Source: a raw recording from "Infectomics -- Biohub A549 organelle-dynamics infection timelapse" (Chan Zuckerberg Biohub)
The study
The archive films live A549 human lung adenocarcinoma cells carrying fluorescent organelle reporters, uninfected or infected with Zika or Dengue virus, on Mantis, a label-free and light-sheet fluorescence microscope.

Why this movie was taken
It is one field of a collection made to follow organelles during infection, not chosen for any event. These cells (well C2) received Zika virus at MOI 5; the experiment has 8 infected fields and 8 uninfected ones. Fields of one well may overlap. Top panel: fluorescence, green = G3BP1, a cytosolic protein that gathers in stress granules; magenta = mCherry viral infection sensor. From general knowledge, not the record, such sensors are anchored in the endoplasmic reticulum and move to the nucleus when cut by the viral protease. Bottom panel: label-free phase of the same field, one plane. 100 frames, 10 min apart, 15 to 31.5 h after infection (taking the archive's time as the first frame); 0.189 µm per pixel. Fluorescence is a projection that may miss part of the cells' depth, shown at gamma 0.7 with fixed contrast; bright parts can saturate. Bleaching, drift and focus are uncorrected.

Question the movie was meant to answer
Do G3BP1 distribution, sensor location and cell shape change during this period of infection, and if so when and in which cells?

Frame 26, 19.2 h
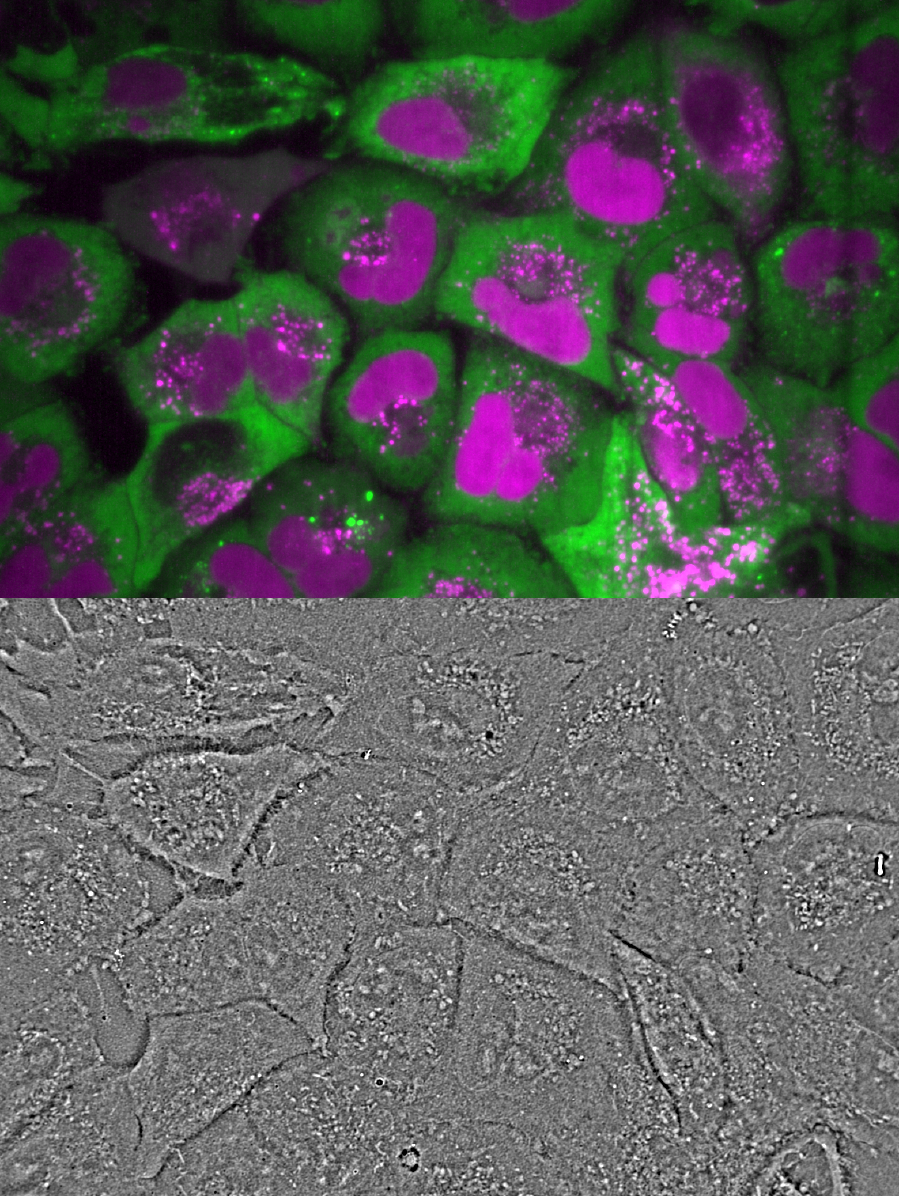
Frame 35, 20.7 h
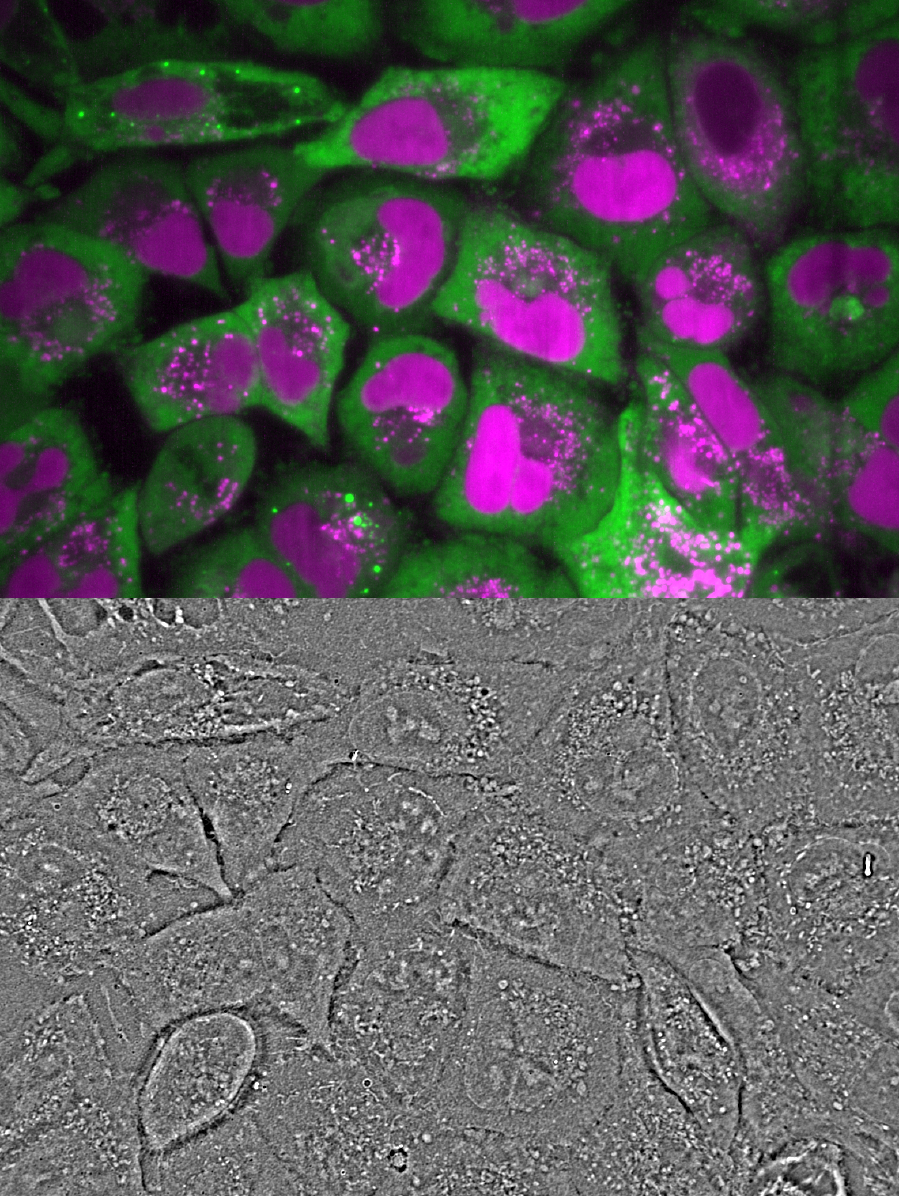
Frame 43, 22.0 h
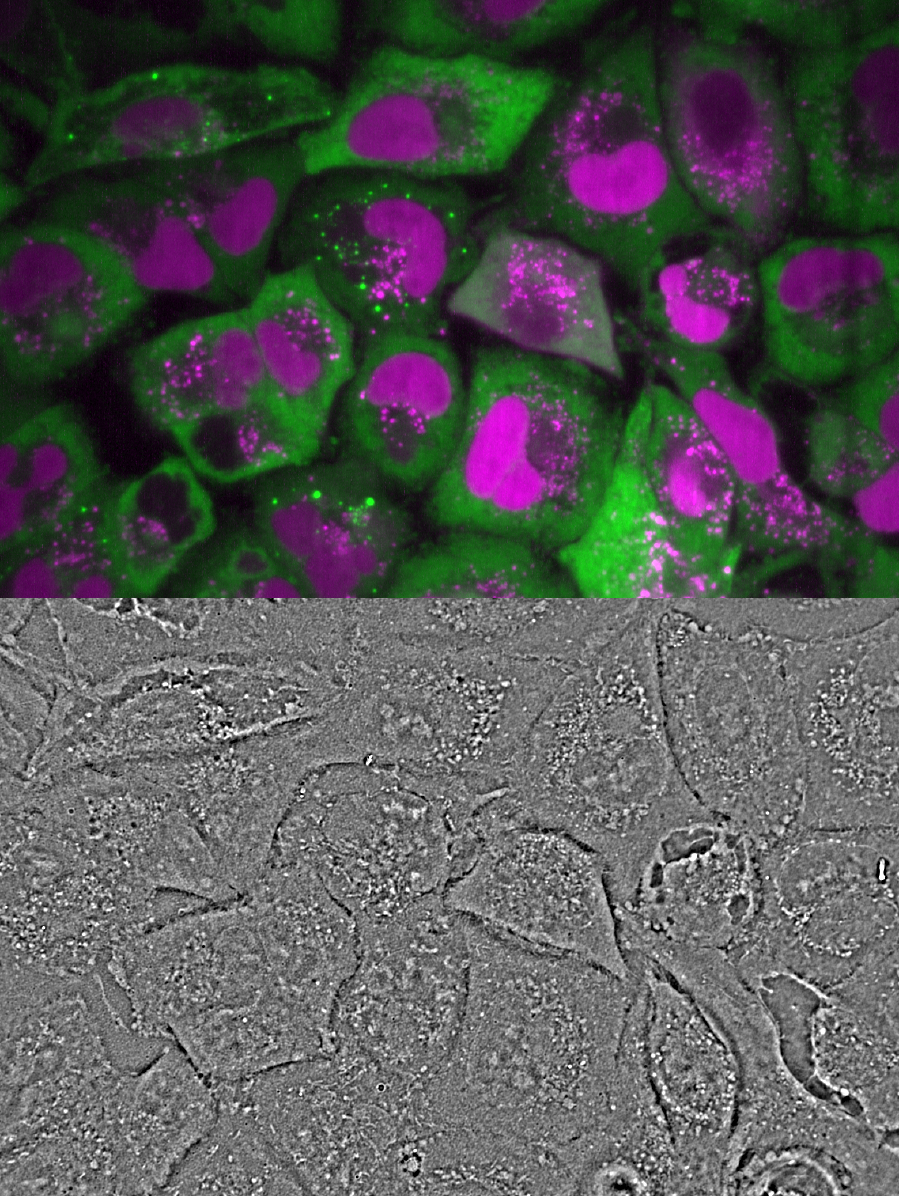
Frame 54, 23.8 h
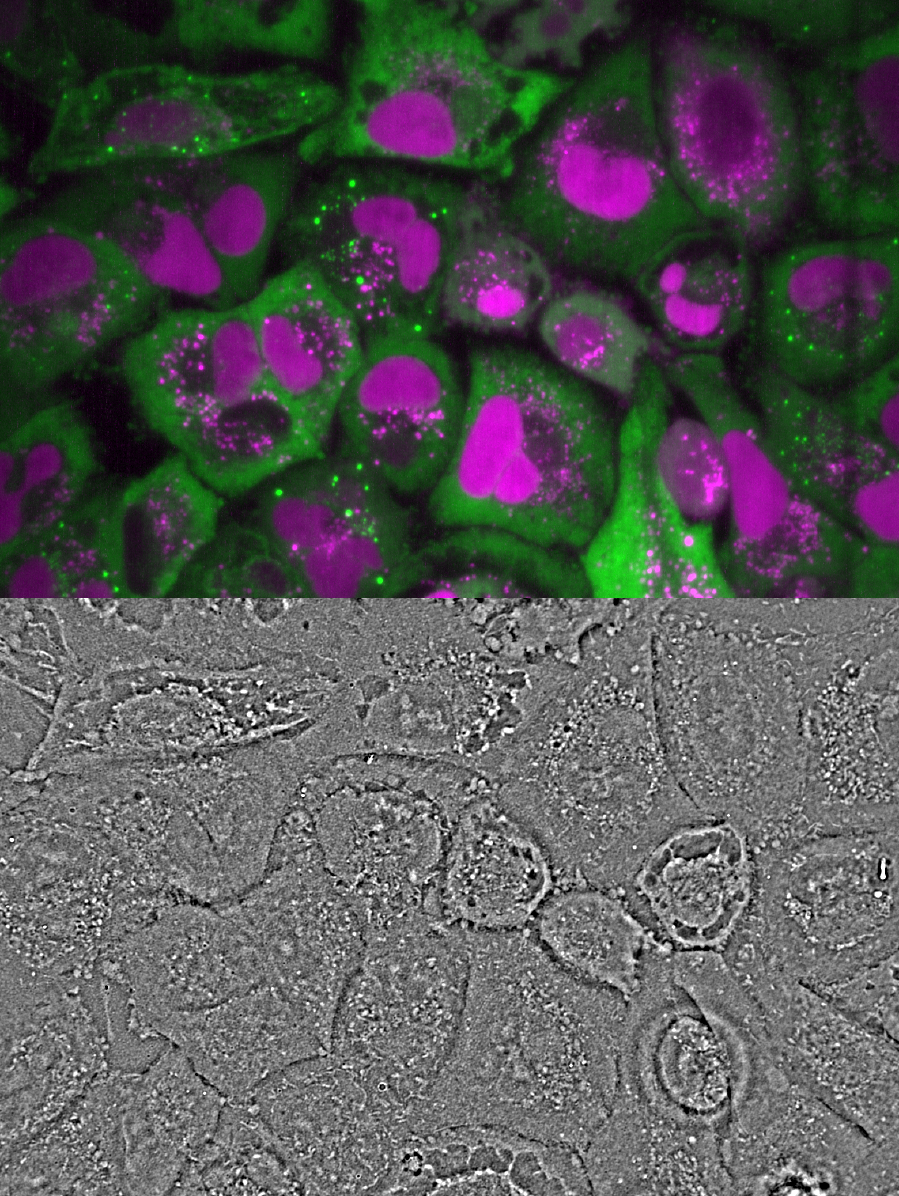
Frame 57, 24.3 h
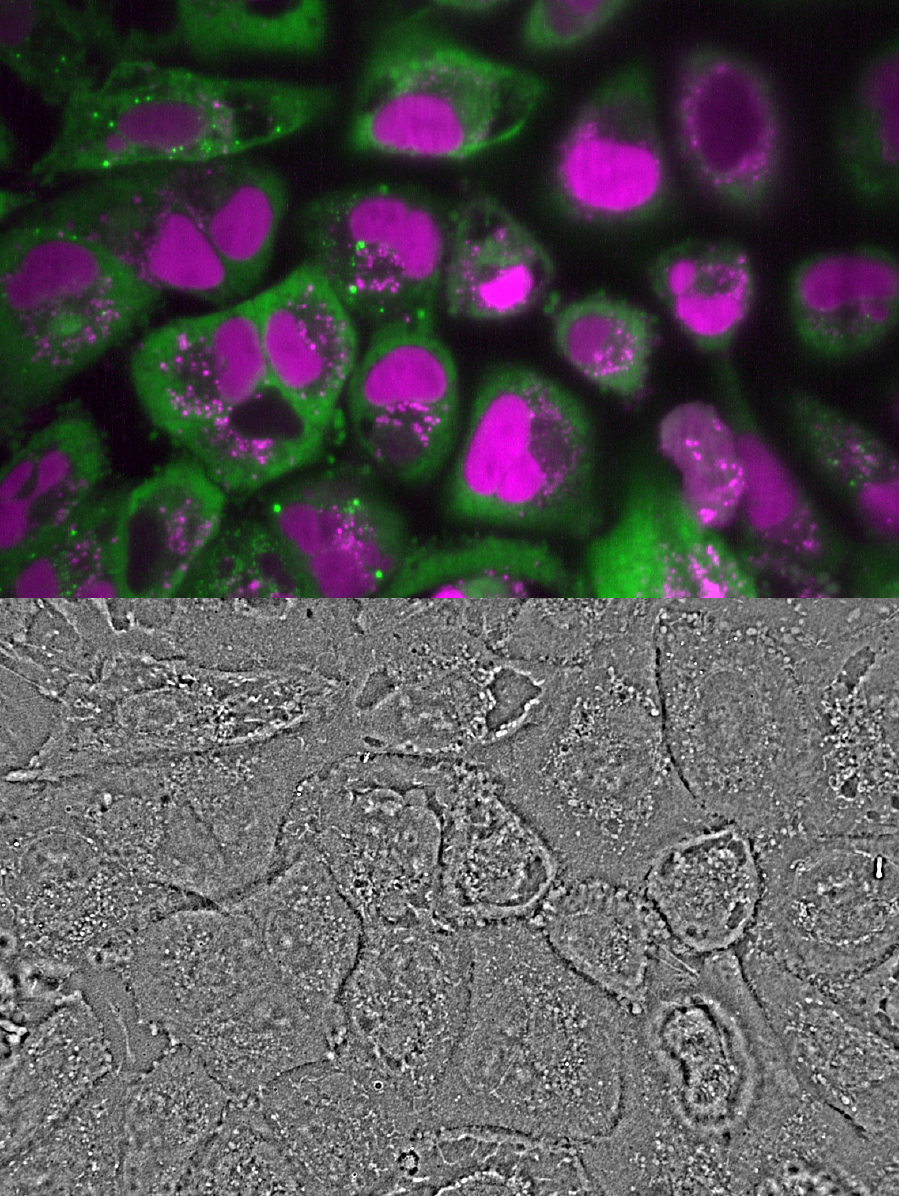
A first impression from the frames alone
G3BP1 foci burst as vacuole-like swelling closes, not while it opens. Seen: in five cells, G3BP1-free spaces open at the margin, then foci appear as or just after the spaces shrink (about 19.2, 21.2, 22.7, 23.3 and 25.2 h). The clearest case is left of centre: G3BP1 is diffuse at 20.8 h, margin spaces open at 21.0 h, and dozens of foci are present at 21.2 h. Known: osmotic and volume changes can condense G3BP1 through crowding as well as through eIF2alpha. Inference: volume recovery may push cells already primed by infection across a condensation threshold. Granules would then report a mechanical or osmotic event rather than RNA sensing alone. The link is not obligatory, because some cells form foci without swelling and others swell without foci.

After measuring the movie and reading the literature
Stress granules sometimes burst as cell vacuoles collapse
In 3 of 21 sudden bursts of G3BP1 granules scored in Zika-infected lung cells (5 counting weaker cases), large empty-looking spaces in the cell collapsed at about the same time, but most bursts happened without such a collapse, so a link is not established.

The link between closing spaces and G3BP1 bursts is not established. The fair test, 13 events in two fields the reader never saw, gives p=0.09. Only 3 of 21 scored events show a clear collapse near foci onset, 5 counting weaker ones.

What is seen is still striking. In Zika-infected A549 cells, diffuse G3BP1 turns into dozens of foci between one 10-minute frame and the next: 13 to 59 spots in the centre-left cell at frame 38, with similar steps in both right-edge cells and the bottom cell. Separately, large G3BP1-free spaces open. Phase, which is unaffected by loss of diffuse G3BP1, shows them too.

Of the reader's five cells, two fit. In the upper right-edge cell, phase space goes 11, 11, 9, 8, then 2% at foci onset and 0 after. The lower right-edge cell refills as its foci appear. In the centre-left cell, called the clearest, foci come at maximum opening. The bottom cell's spaces largely persist, and the elongated cell does not fit. One cell in another C2 field repeats the pattern.

Over all 21 events, phase space fell in 12, rose in 7 and was unchanged in 2. The mean fall exceeds shuffled times (p=0.016; rank p=0.010), but this includes the cells that suggested the idea, and the amplitude test fails without the strongest (p=0.14; rank p=0.024). The green measure shows no closing (p=0.96). Several bursts have no such spaces, others occur while spaces persist or grow, and one heavily vacuolated cell shows no comparable burst in the frames sampled.

Could the imaging produce it? Projection glitches at frames 36 and 57 affect single frames, including one scored event; they do not explain main 38, 47 and 51. Foci outside the projected depth, and clefts instead of vacuoles, cannot be fully excluded without stacks or a membrane dye.

Cause is untested. Volume recovery should dilute the cytosol, so crowding predicts bursts during opening, the wrong direction. Loosely coupled stress responses fit best. Leakage is a rival: G3BP1 granules form fast at damaged endolysosomes (PMC10686833), but foci here are cell-wide. In two uninfected fields no such bursts or large spaces were seen in the frames viewed, though the detector itself is not specific.

The record reports none of this, and the searches found no matching paper. Left as new is only the order of events in these few cells.

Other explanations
1) Pure coincidence of two common infection responses: about 0.2. For: 16 of 21 events lack even a weak collapse; new-field p=0.09. Against: near-synchrony in main 47, main 51 and other5 42.

2) Vacuole rupture or leak triggers granules (compare PMC10686833): about 0.1. For: speed and coincidence in 3 events. Against: foci are cell-wide, not seen concentrated at the spaces; most bursts have no collapse. Untested: no membrane-damage marker.

3) Crowding or osmotic threshold from volume recovery (reader): about 0.06. Fluid returning to the cytosol should dilute G3BP1, so crowding predicts bursts during opening. It survives only if fluid leaves the cell; volume was not measured.

4) Focus or depth artefact hiding earlier foci: about 0.04 for main 38, 47, 51. Diffuse G3BP1 drops as many foci appear, with neighbours unchanged in the same frames. The z-stack test cannot be run on this projection.

Separate question, not excluded: the spaces may be extracellular clefts under or through the cell rather than vacuoles (phase is one plane, no membrane marker).

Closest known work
Nearest opened: PMC10686833 (passages). G3BP1 granules form rapidly at damaged endolysosomal membranes and plug them. Same: fast G3BP1 condensation tied to an endomembrane event. Differs: chemical damage, granules at the damage site, no virus, no large-vacuole collapse. Left as new: only the order of space collapse and cell-wide burst in 3 (at most 5) of 21 events.
PMC6613768 (opened, passages): Zika disrupts arsenite-induced stress granules and redistributes their proteins. Differs: immunofluorescence; no vacuole timing in the passages returned.
PMC7948973 (abstract only): hyperosmotic condensation and crowding, background to the reader's mechanism.
PMC8712688 (abstract only): G3BP1/2 not required for sorbitol-induced granules.
PMC6971992 (abstract only): Zika remodelling of the ER, a possible origin of the spaces.
Zika-induced massive vacuolization is recalled from memory; the search did not return that paper.

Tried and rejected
Whole-field spot count: dominated by texture and glitches. Green-based space area: picks up edges and changes with G3BP1 depletion; its null (p=0.96) goes against the claim and is reported, though not decisive. Phase dark-area measure: finds the visible upper right-edge case but misses small vacuoles (other3 frame 20 reads 0 though spaces show in green), so the 21-event count may miss small collapses. Other3 39 is ambiguous: 2-3% phase space until about five frames before foci. Fixed ROIs lose moving cells: other5 34 later rounds up. Event choice was not fully blind: the elongated cell was added from the reader's list, and some edge, glitch and lower-ranked hits were dropped. The burst detector is not specific: one uninfected field gave 14 hits of 10 or more (5 of 15 or more), close to infected fields (16-25), the other gave 1 and 0. Four of those five were listed; three fall in the shifted frame 49 and one in frame 35 near a dividing cell, with no foci when viewed; the fifth was not viewed.

